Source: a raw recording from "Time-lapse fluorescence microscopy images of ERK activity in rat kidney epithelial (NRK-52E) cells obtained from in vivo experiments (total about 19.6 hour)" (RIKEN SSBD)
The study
The authors examine ERK activity in single cells and how it relates to cell density and proliferation. The cells are cultured NRK-52E rat kidney epithelial cells; the archive's "in vivo" is taken to mean living cultured cells.

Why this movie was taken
Its specific purpose is not stated. No stimulus or drug is recorded; medium and plating density are unknown. Cells express a CFP/YFP FRET biosensor, inferred to be nuclear EKAREV-NLS, so bright ovals are nuclei and cell outlines are not shown. Both panels show the same field. Left, grey: CFP + FRET intensity (sensor location, not activity). Right: FRET/CFP ratio as hue, from blue (1.4 or less, low ERK activity) through green (1.75) to red (2.1 or more, high); brightness follows intensity. Hue is unreliable in dim objects and at rims, and the sensor also responds to CDK1 around mitosis. One plane, 465 frames, 3 min apart, 0 to 23 h 13 min by file timestamps. The listed scale, 0.37 µm per movie pixel, is uncertain. Images are background-subtracted (inferred), smoothed for the ratio and enlarged 2x, with fixed contrast and no bleach correction.

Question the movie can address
How, if at all, does the FRET/CFP ratio vary over time and between individual cells, and does the number or arrangement of nuclei change?

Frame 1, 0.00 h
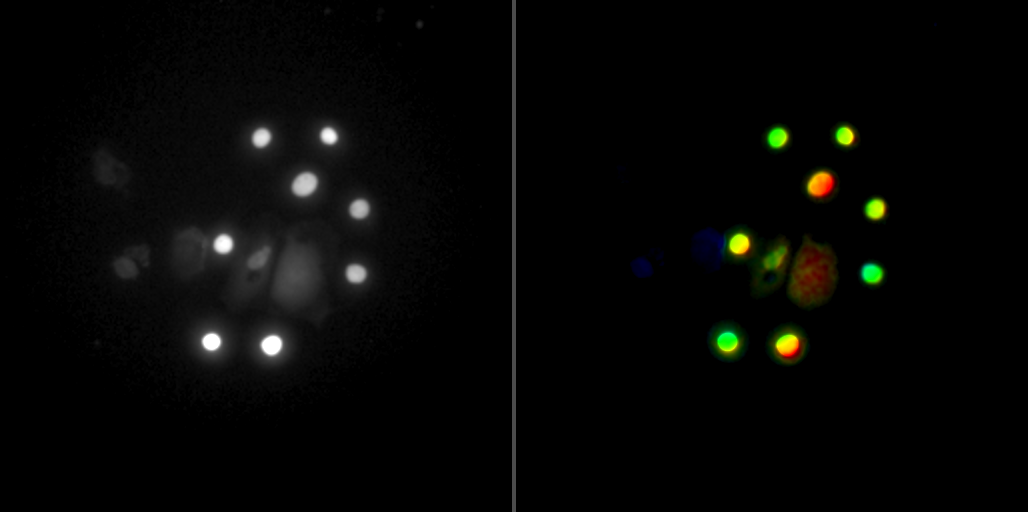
These are kidney tubule epithelial cells, whose growth-factor receptors can drive Ras, Raf, MEK and finally ERK, a kinase that enters the nucleus and promotes transcription and cell-cycle entry. The inferred biosensor sits in the nucleus: when ERK phosphorylates its substrate segment, the sensor folds, CFP and YFP come closer, and FRET/CFP rises. Phosphatases reverse this, so the ratio follows the balance between ERK and phosphatase activity. In other work on this cell line, ERK pulses arise spontaneously or spread from neighbours, with frequency depending on density [PMC6387119]. Here the recording can test whether each cell holds its level or pulses, and whether nuclei multiply or rearrange.

At the start, eight strongly labelled nuclei form a loose, sparse group, though unlabelled cells could lie between them. ERK activity already differs among them: the largest of these nuclei has a high ratio, several are intermediate to fairly high, and two are clearly lower, so even close neighbours do not share one level. One frame cannot distinguish stable differences from pulses caught at different phases. The large dim cell inside the group shows no nuclear boundary and reads high throughout its body, so its nuclear envelope may already have broken down for mitosis; a damaged cell is the alternative. The faintest bodies, probably weak expressors or debris, cannot be interpreted. No nucleus shows a separating pair.

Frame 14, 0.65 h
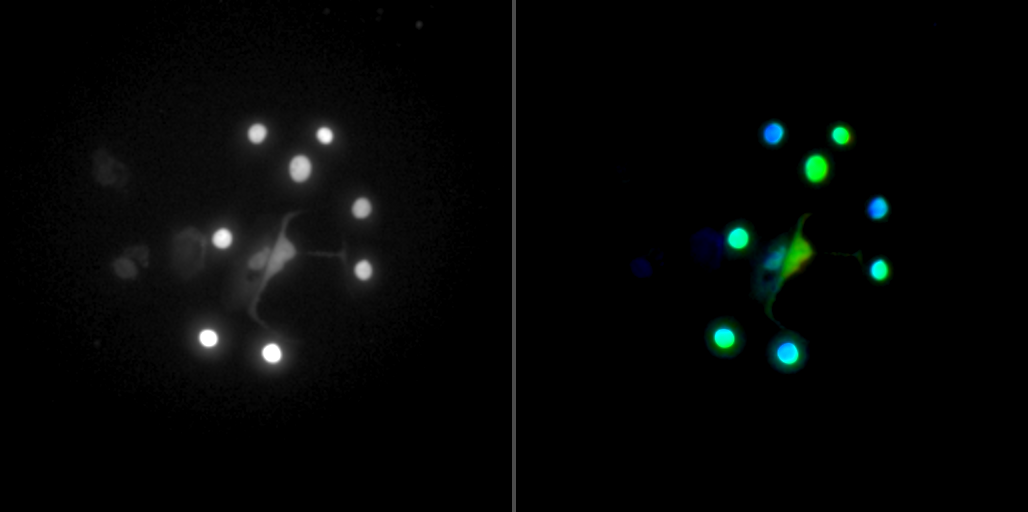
Most cells lower their nuclear ERK activity during the first 10 to 20 minutes, yet three break from the group, which argues for cell-by-cell pulsing. The upper-left nucleus climbs to a high ratio at about 0.2 h, then falls to the low end by 0.55 h. The lower nucleus on the right edge drops first, rises around 0.45 to 0.55 h, and falls again, and the upper-right nucleus makes a smaller rise near 0.4 h. Phosphatases are probably outpacing ERK after each brief burst of Ras–Raf–MEK input. The shared early fall may reflect recovery from handling, though this cannot be tested here.

The large dim cell, with sensor throughout its body, contracts from about 0.3 h, leaving thin tethers still attached toward its neighbours. Its ratio stays very high until about 0.55 h and then starts to fall. Mitosis would explain this: nuclear envelope breakdown would disperse the sensor, and CDK1 could raise its ratio. Dying or simple retraction remains possible, as no daughters are visible. The eight bright nuclei remain, barely rearranged.

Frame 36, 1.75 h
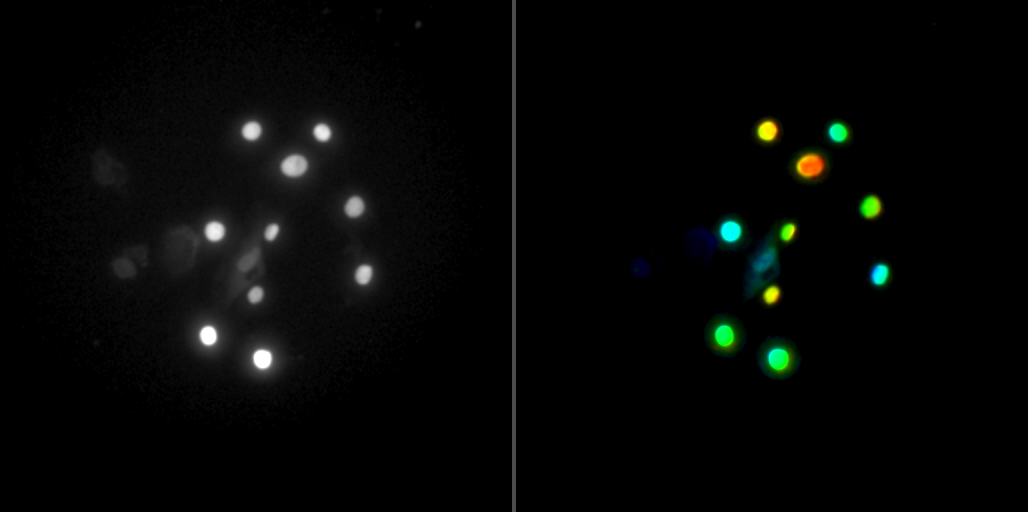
The contracted central cell was in mitosis and has now divided, which rules out the earlier alternatives of death or simple retraction. Its high ratio collapses between about 0.6 and 0.85 h as the body elongates, fitting mitotic exit: cyclin B is probably destroyed, CDK1 shuts off and phosphatases strip the sensor. By 1.00 h two small nuclei condense out of the diffuse signal, and by 1.40 h the cytoplasm has nearly emptied, as re-formed envelopes let the NLS import the sensor. The dim cell between the daughters is a separate neighbour.

Both daughters start with low ERK activity, then recover at different times: one is up by 1.40 to 1.55 h, its sister only by 1.75 h. Sharing a mother therefore does not synchronise them.

Elsewhere, pulsing is clear. The upper nucleus on the right edge peaks near 0.85 and 1.60 h with a trough between, and the top two nuclei pulse as well. The largest nucleus behaves differently: its ratio climbs slowly and smoothly for over an hour, then steepens sharply to a high level by 1.75 h, unlike the rise and fall of a pulse. The nucleus left of the daughters stays fairly low.

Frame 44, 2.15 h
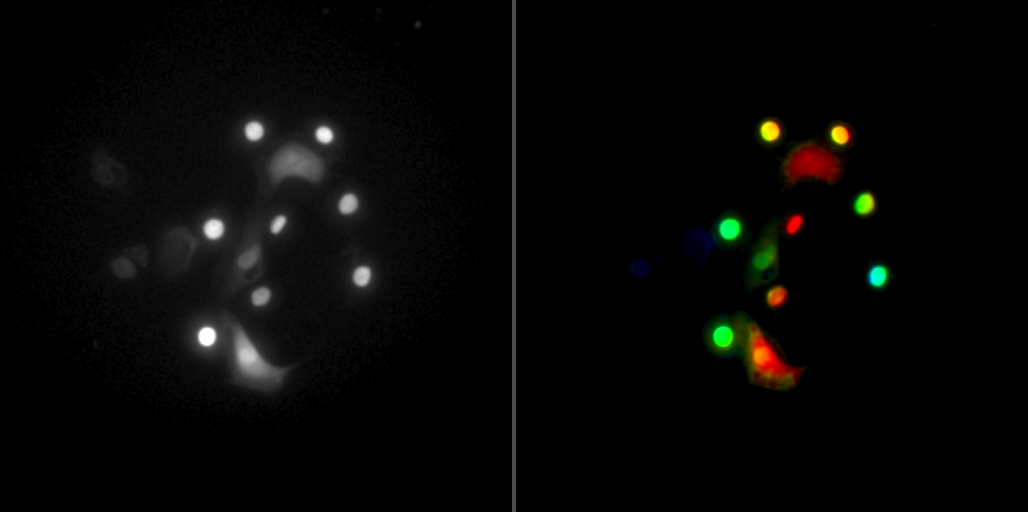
Two more cells enter mitosis, and as their nuclear envelopes break down the sensor floods the cytoplasm and reveals each cell's outline. The largest nucleus begins leaking at 1.80 h and has lost its boundary by 1.85 to 1.90 h; the lowest nucleus leaks at 2.10 h and has spilled widely by 2.15 h. Both ratios climb to high values, probably because CDK1 phosphorylates the sensor, so the largest nucleus's slow climb and 1.75 h surge are best read as the approach to mitosis. The first division here supports this over nuclear rupture, though no daughters exist yet. The upper cell's edge is already pulling inward, probably the start of rounding.

Genuine ERK pulsing continues in interphase cells. The lower right-edge nucleus rises and falls within about 20 minutes, peaking at 1.90 h. Both daughters now reach high activity, the lower by 1.95 h and its sister by 2.10 h, so they remain out of step. The two nuclei above the dividing cell are also elevated, but a signal from it cannot be inferred.

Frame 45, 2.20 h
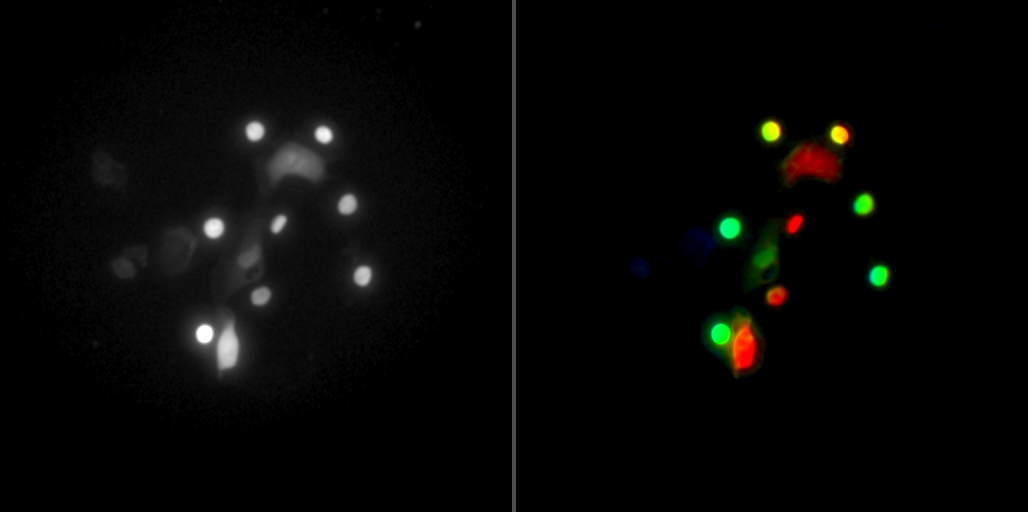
The lowest cell lets go of its surroundings and pulls in within a single three-minute step, which supports mitotic entry. At 2.15 h it was still spread, with a pointed tail and a nuclear outline. By 2.20 h the tail has gone, the body is a compact spindle pressed against its neighbour, and the outline is no longer distinct. In other mitotic cells, CDK1 helps dismantle focal adhesions while RhoA and ROCK tighten the actomyosin cortex. Here, tension probably snapped back once the trailing adhesion failed. Its signal brightens, probably because the same sensor is now packed into a thicker body, and its ratio becomes more uniformly high, fitting CDK1 activity.

The upper mitotic cell lost its nuclear boundary earlier, yet remains broad and curved, so retraction does not follow envelope breakdown at a fixed delay. Among interphase cells, the lower right-edge nucleus rises from its trough, possibly starting another ERK pulse, while both daughters stay high.

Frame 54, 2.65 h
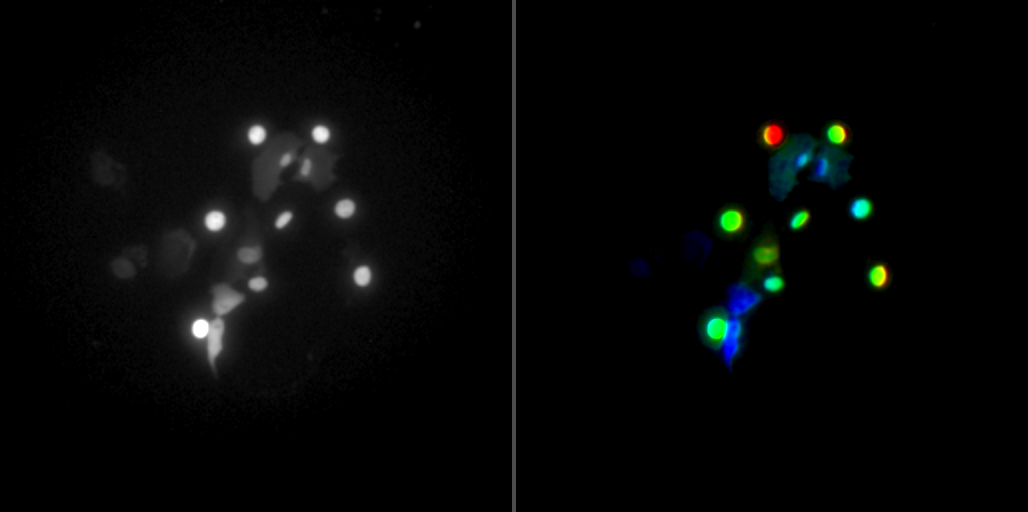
Both mitotic cells exit mitosis and divide, and the sensor's collapse tracks the process. The upper cell's ratio drops from high to intermediate by 2.30 h and is low by 2.50 h; the lower cell stays high until 2.40 h, then plunges by 2.50 h. Each fall begins roughly 0.3 to 0.4 h after envelope breakdown, probably when cyclin B destruction stops CDK1 and phosphatases strip the sensor. The lower cell elongates, then pinches into two by 2.60 h, its sensor still diffuse. The upper pair is further along, with two small nuclei importing sensor by 2.60 to 2.65 h. The upper cell divided while still flat, so its edge retraction, read earlier as rounding, never produced a compact cell.

The older daughters lose ERK activity almost together, so sisters can be partly in step. The two right-edge cells both peak near 2.40 h, but only the upper then falls low. The dim cell between the older daughters flares near 2.50 h and settles back to an intermediate ratio. The upper-left cell surges at 2.65 h; its nucleus is intact, so an ERK pulse is likely.

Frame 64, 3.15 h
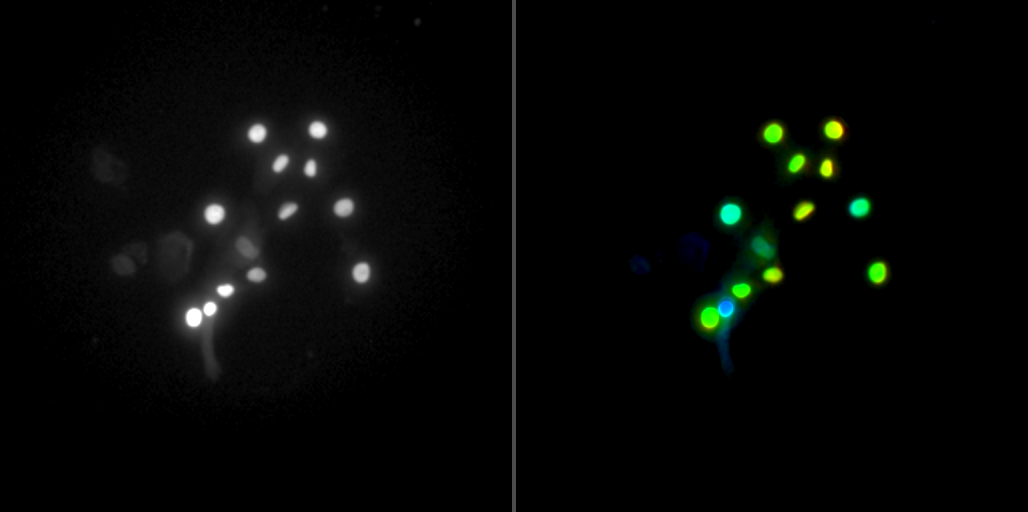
The four newest daughters rebuild their nuclei and regain sensor phosphorylation, each at its own pace. The upper pair rises together from low to intermediate by 2.90 h and fairly high by 3.15 h, as import nearly empties their cytoplasm. The lower pair forms compact nuclei by 2.90 h; one sister then climbs to intermediate by 3.15 h while the other stays low, with sensor still in its long tail. ERK signalling probably resumes after mitotic exit at a delay set separately in each cell.

Interphase cells keep pulsing. The older daughters rise from low to high together near 2.80 h and fall by 3.00 h, again partly in step. The neighbour touching the lower pair peaks at 2.90 h, and the dim cell between the older daughters flares at 3.00 to 3.05 h before dropping by 3.15 h. These staggered peaks could reflect local relay, but independent pulses explain them equally well. The upper-left cell's surge subsides without division, supporting an ERK pulse.

Three divisions have now raised the strongly labelled nuclei from eight to twelve.

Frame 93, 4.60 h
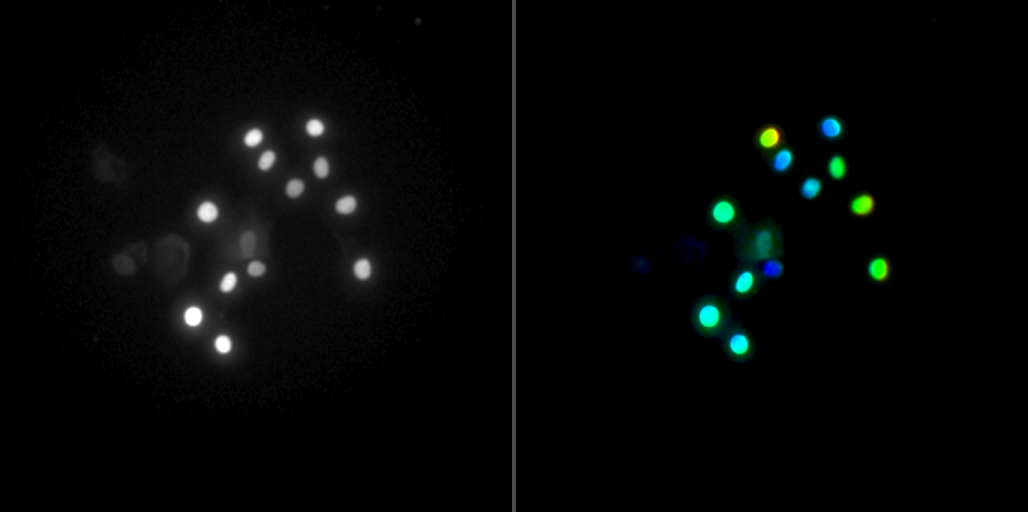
ERK activity fires across almost the whole group at once: ten of the twelve bright nuclei peak between about 3.20 and 3.40 h, including all six daughters and the two top cells. The cell to the left stays low and the upper right-edge cell rises only slightly, so a lighting change cannot explain it. A shared burst of EGFR ligand or fast relay would fit; in other work on these cells, proteases shed EGF-family ligands that excite neighbours [PMC6387119].

The upper cells then fall together. The upper-right cell is down by 3.40 h, and by 3.65 h the upper-left cell, both recent daughters and the upper older daughter are low too, probably through negative feedback after the common burst. Recovery is separate: one upper daughter is up by 4.10 h while its sister stays low, and the lower older daughter holds high until 4.10 h before falling to the lowest level by 4.60 h. The lagging lower daughter, high by 3.25 h, stays intermediate while its sister falls low.

The lagging daughter's nucleus moves past its neighbour toward its former tail, probably through migration. Its cytoplasmic signal fades, consistent with nuclear import, so the tail may persist unlabelled. Twelve bright nuclei remain, with no new division.

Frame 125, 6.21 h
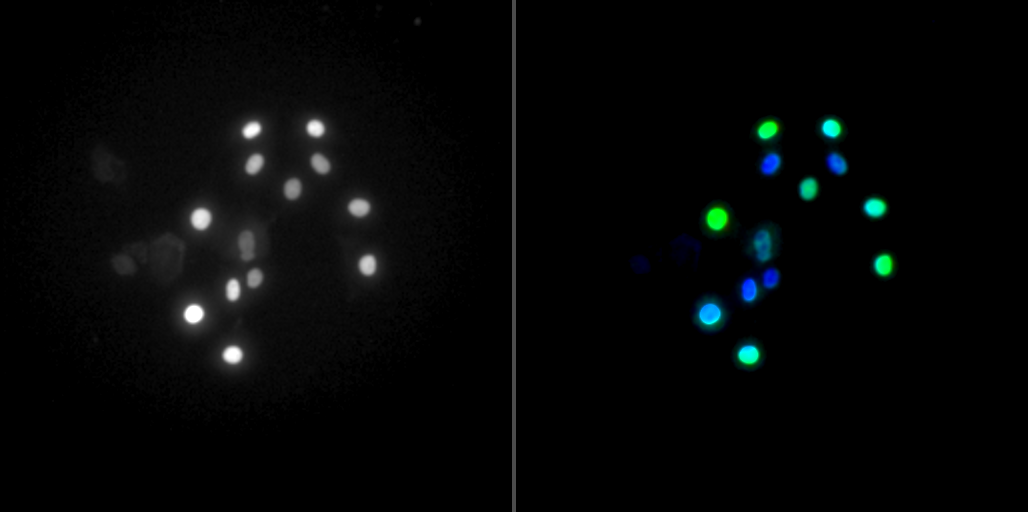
Strong, brief ERK pulses appear one after another in neighbouring upper cells. The upper-right cell peaks at 5.05 h, the daughter below it at 5.10 h and the upper right-edge cell, very strongly, at 5.15 h. As these fall, the upper-left cell, the other upper daughter and the upper older daughter rise, peaking at 5.35 to 5.45 h. The order and adjacency fit relay, in which ligand released by an active cell excites its neighbours through EGFR. Over this interval as a whole, however, neighbours coincide no more often than chance would give, so relay is not established. The upper older daughter fires strongly again near 5.90 h together with the upper right-edge cell, while its other close neighbours stay lower, so cells can also fire without most of the group.

The lower cells are quieter. After 5.15 h three there show only weak, short rises, while the lowest nucleus pulses at 4.80 h, dips near 5.05 h and is raised again from 5.20 to 5.75 h before declining. Feedback or ligand supply may differ between cells.

Twelve strongly labelled nuclei remain, without division; the lowest drifts away from its neighbour, probably by migration.

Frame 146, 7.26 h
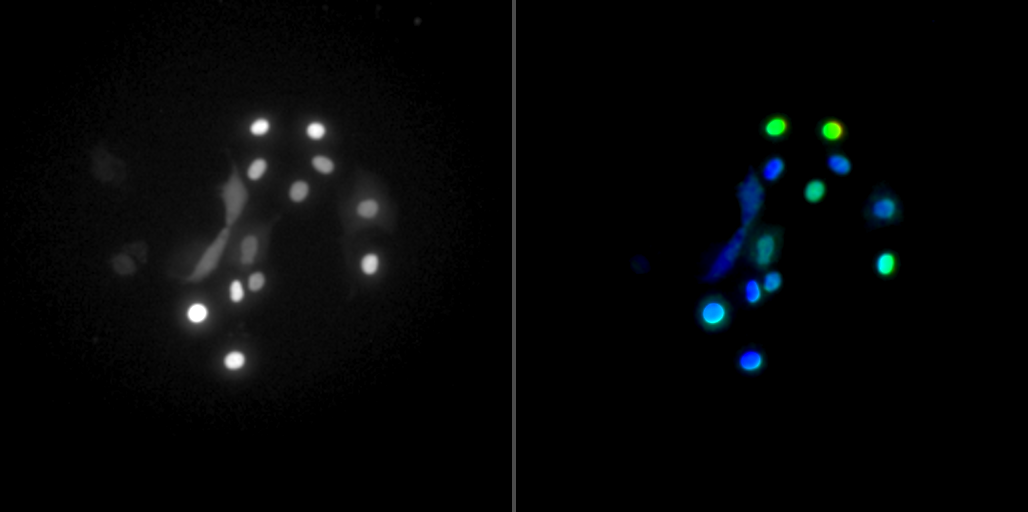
A fourth cell, to the left of the dim central cell, passes through mitosis and divides. Its ratio has climbed slowly while its nucleus is intact; sensor starts to spill at 6.66 h, and by 6.71 h it fills a spindle-shaped body at very high ratio, fitting envelope breakdown and CDK1 activity. The ratio collapses between 6.91 and 7.11 h as two bodies separate, consistent with mitotic exit. At 7.26 h they remain joined by a narrow bridge, spreading again, without clear nuclei.

The upper right-edge cell behaves differently. It leaks mildly at 6.26 h and refills within minutes, then leaks heavily at 7.06 h, its nucleus still visible and its ratio falling. At 7.01 h that nucleus carries a small bulge, which is gone once the sensor spills. Temporary nuclear rupture is therefore likelier than mitosis; in other cells, blebs form first and ruptures follow [PMC13761373].

Elsewhere, one upper daughter pulses alone near 6.36 h. Five other cells peak within ten minutes, from 6.66 to 6.81 h, as the fourth cell enters mitosis, perhaps by coincidence. A lower nucleus fires strongly at 6.56 h, and its adjacent neighbour rises only weakly a quarter of an hour later.

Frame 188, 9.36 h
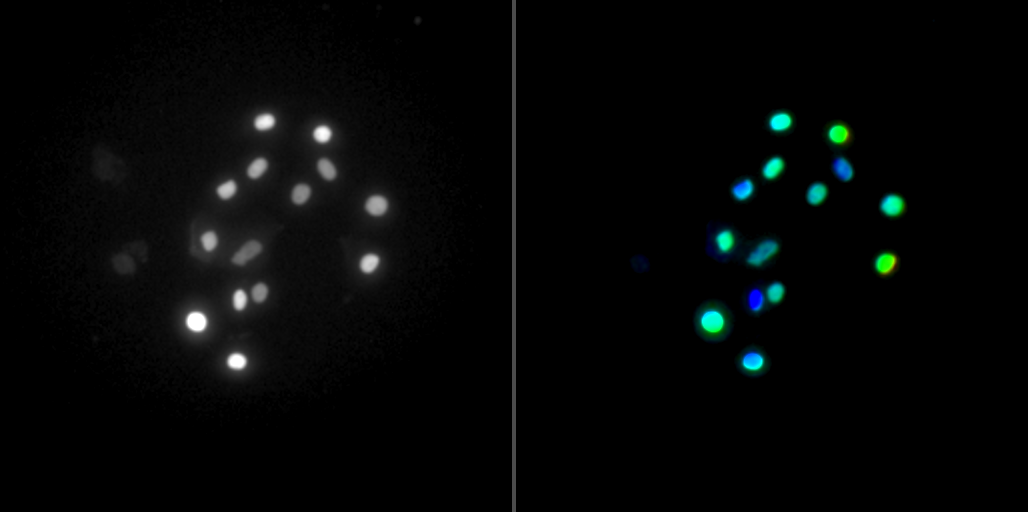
The newest pair finishes rebuilding its nuclei, again at different speeds. The upper daughter has a compact nucleus with an intermediate ratio by 7.61 h, while its sister's sensor is still mostly diffuse and low. By 7.96 h the sister has caught up, with a small, very active nucleus. The upper daughter then falls low by 8.4 h just as the lower peaks again. This division brings the strongly labelled nuclei to thirteen.

The upper right-edge cell re-concentrates its sensor by 7.61 h, bulges briefly at 7.86 h, then spills sensor at 7.91 h and again at 8.26 h with a nucleus still visible, and recovers by 8.66 h without dividing. Repeated loss and recovery strengthens nuclear rupture and repair over mitosis, though the cause is unknown. Its ratio is high near 8.55 h and again near 9.0 h, with a dip between, then falls.

The two adjacent nuclei below the dim central cell pulse nearly together, the left first: it peaks at 7.46 h and its partner at 7.61 h, then both near 8.6 h. This points to a shared or relayed signal between them. The lower cells to either side stay mostly low.

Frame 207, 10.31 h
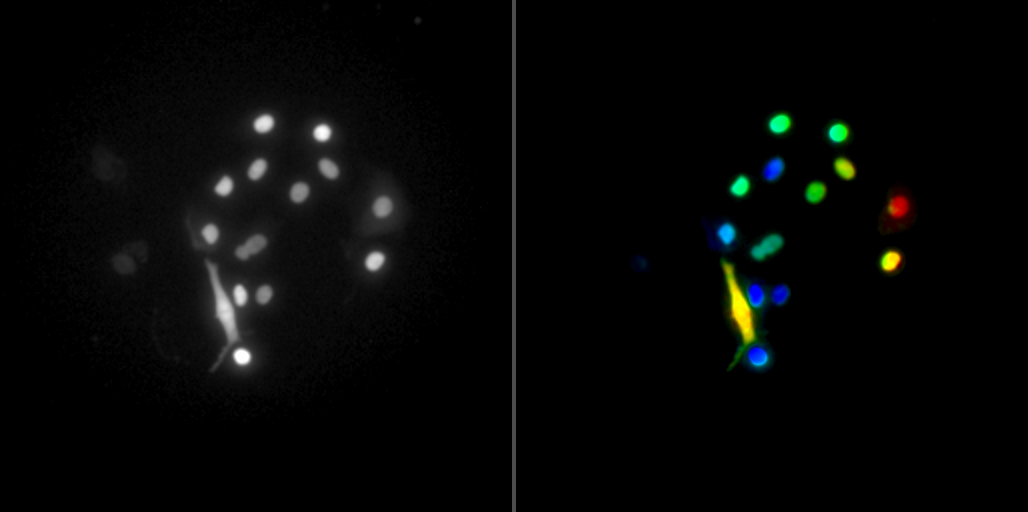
A fifth cell, the large bright nucleus at the lower left of the group, enters mitosis. Its ratio is high by 10.01 h and sensor then leaks around a still distinct nucleus; by 10.16 h the sensor fills an elongated body, showing envelope breakdown. By 10.31 h the cell has narrowed into a tailed spindle and its ratio is starting to fall, perhaps as CDK1 activity declines, but it has not divided.

The upper right-edge cell ruptures again at 9.66 h, its fifth and heaviest leak so far: by 9.86 h its nucleus barely stands out, and half of the spilled sensor takes about 18 minutes to return. The ratio sinks during the leak and becomes very high from 10.1 h as the nucleus refills. A dip then a rebound also followed earlier leaks, so resealing may be followed by ERK activation, or by altered sensor access to phosphatases.

Pulses pass among the cells nearby. The upper of the newest daughters peaks at 9.76 h, the adjacent pair below the dim central cell at 9.91 to 9.96 h and the other newest daughter at 10.06 h. The pair's joint firing strengthens the case for shared signalling, and the sequence fits relay or chance.

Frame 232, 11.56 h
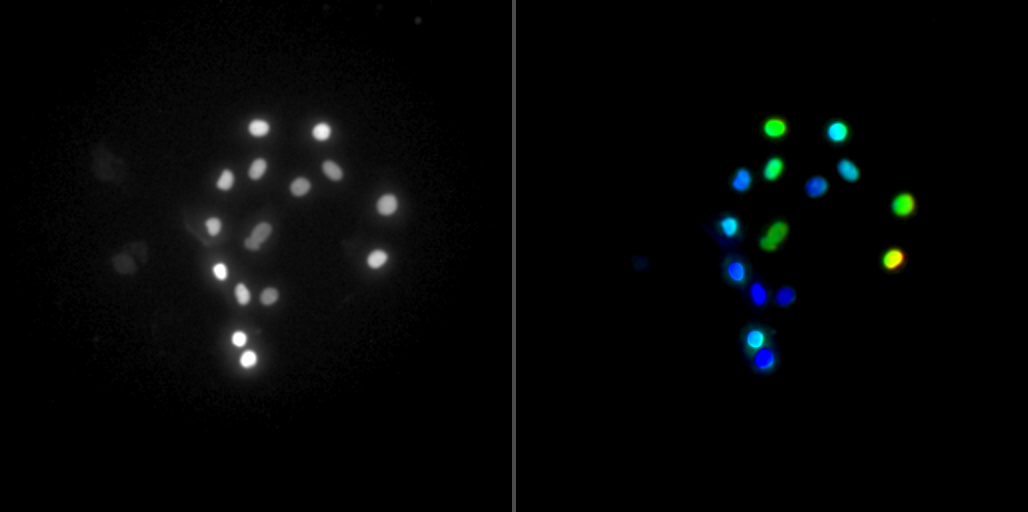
The fifth mitotic cell divides, and its sensor is stripped sharply, fitting loss of CDK1 activity and phosphatase action. Its ratio falls from high to low by 10.51 h; two nuclei condense in the long shared body by 10.71 h, and their cytoplasm is nearly empty by 11.16 h as import resumes. Both daughters stay low, with only the lower rising slightly by 11.56 h, slower than most earlier daughters. Their neighbours are mostly low too, so local signalling may be weak. Strongly labelled nuclei now number fourteen.

In the adjacent pair, the left nucleus rises weakly near 10.6 h without its partner, then peaks at 10.96 h with its partner rising more modestly three minutes later. This fits relay, or shared input that the two read with different strength.

Several upper cells peak in turn, one upper daughter very high at 10.71 h, the leftmost upper cell at 10.81 h and the upper-left cell at 10.86 h, and fall together by 11.16 h. The lower right-edge cell keeps pulsing, high near 11.1 and 11.6 h with a dip between. The dim central cell leaks sensor near 10.46 h while its nucleus persists, possibly a transient rupture.

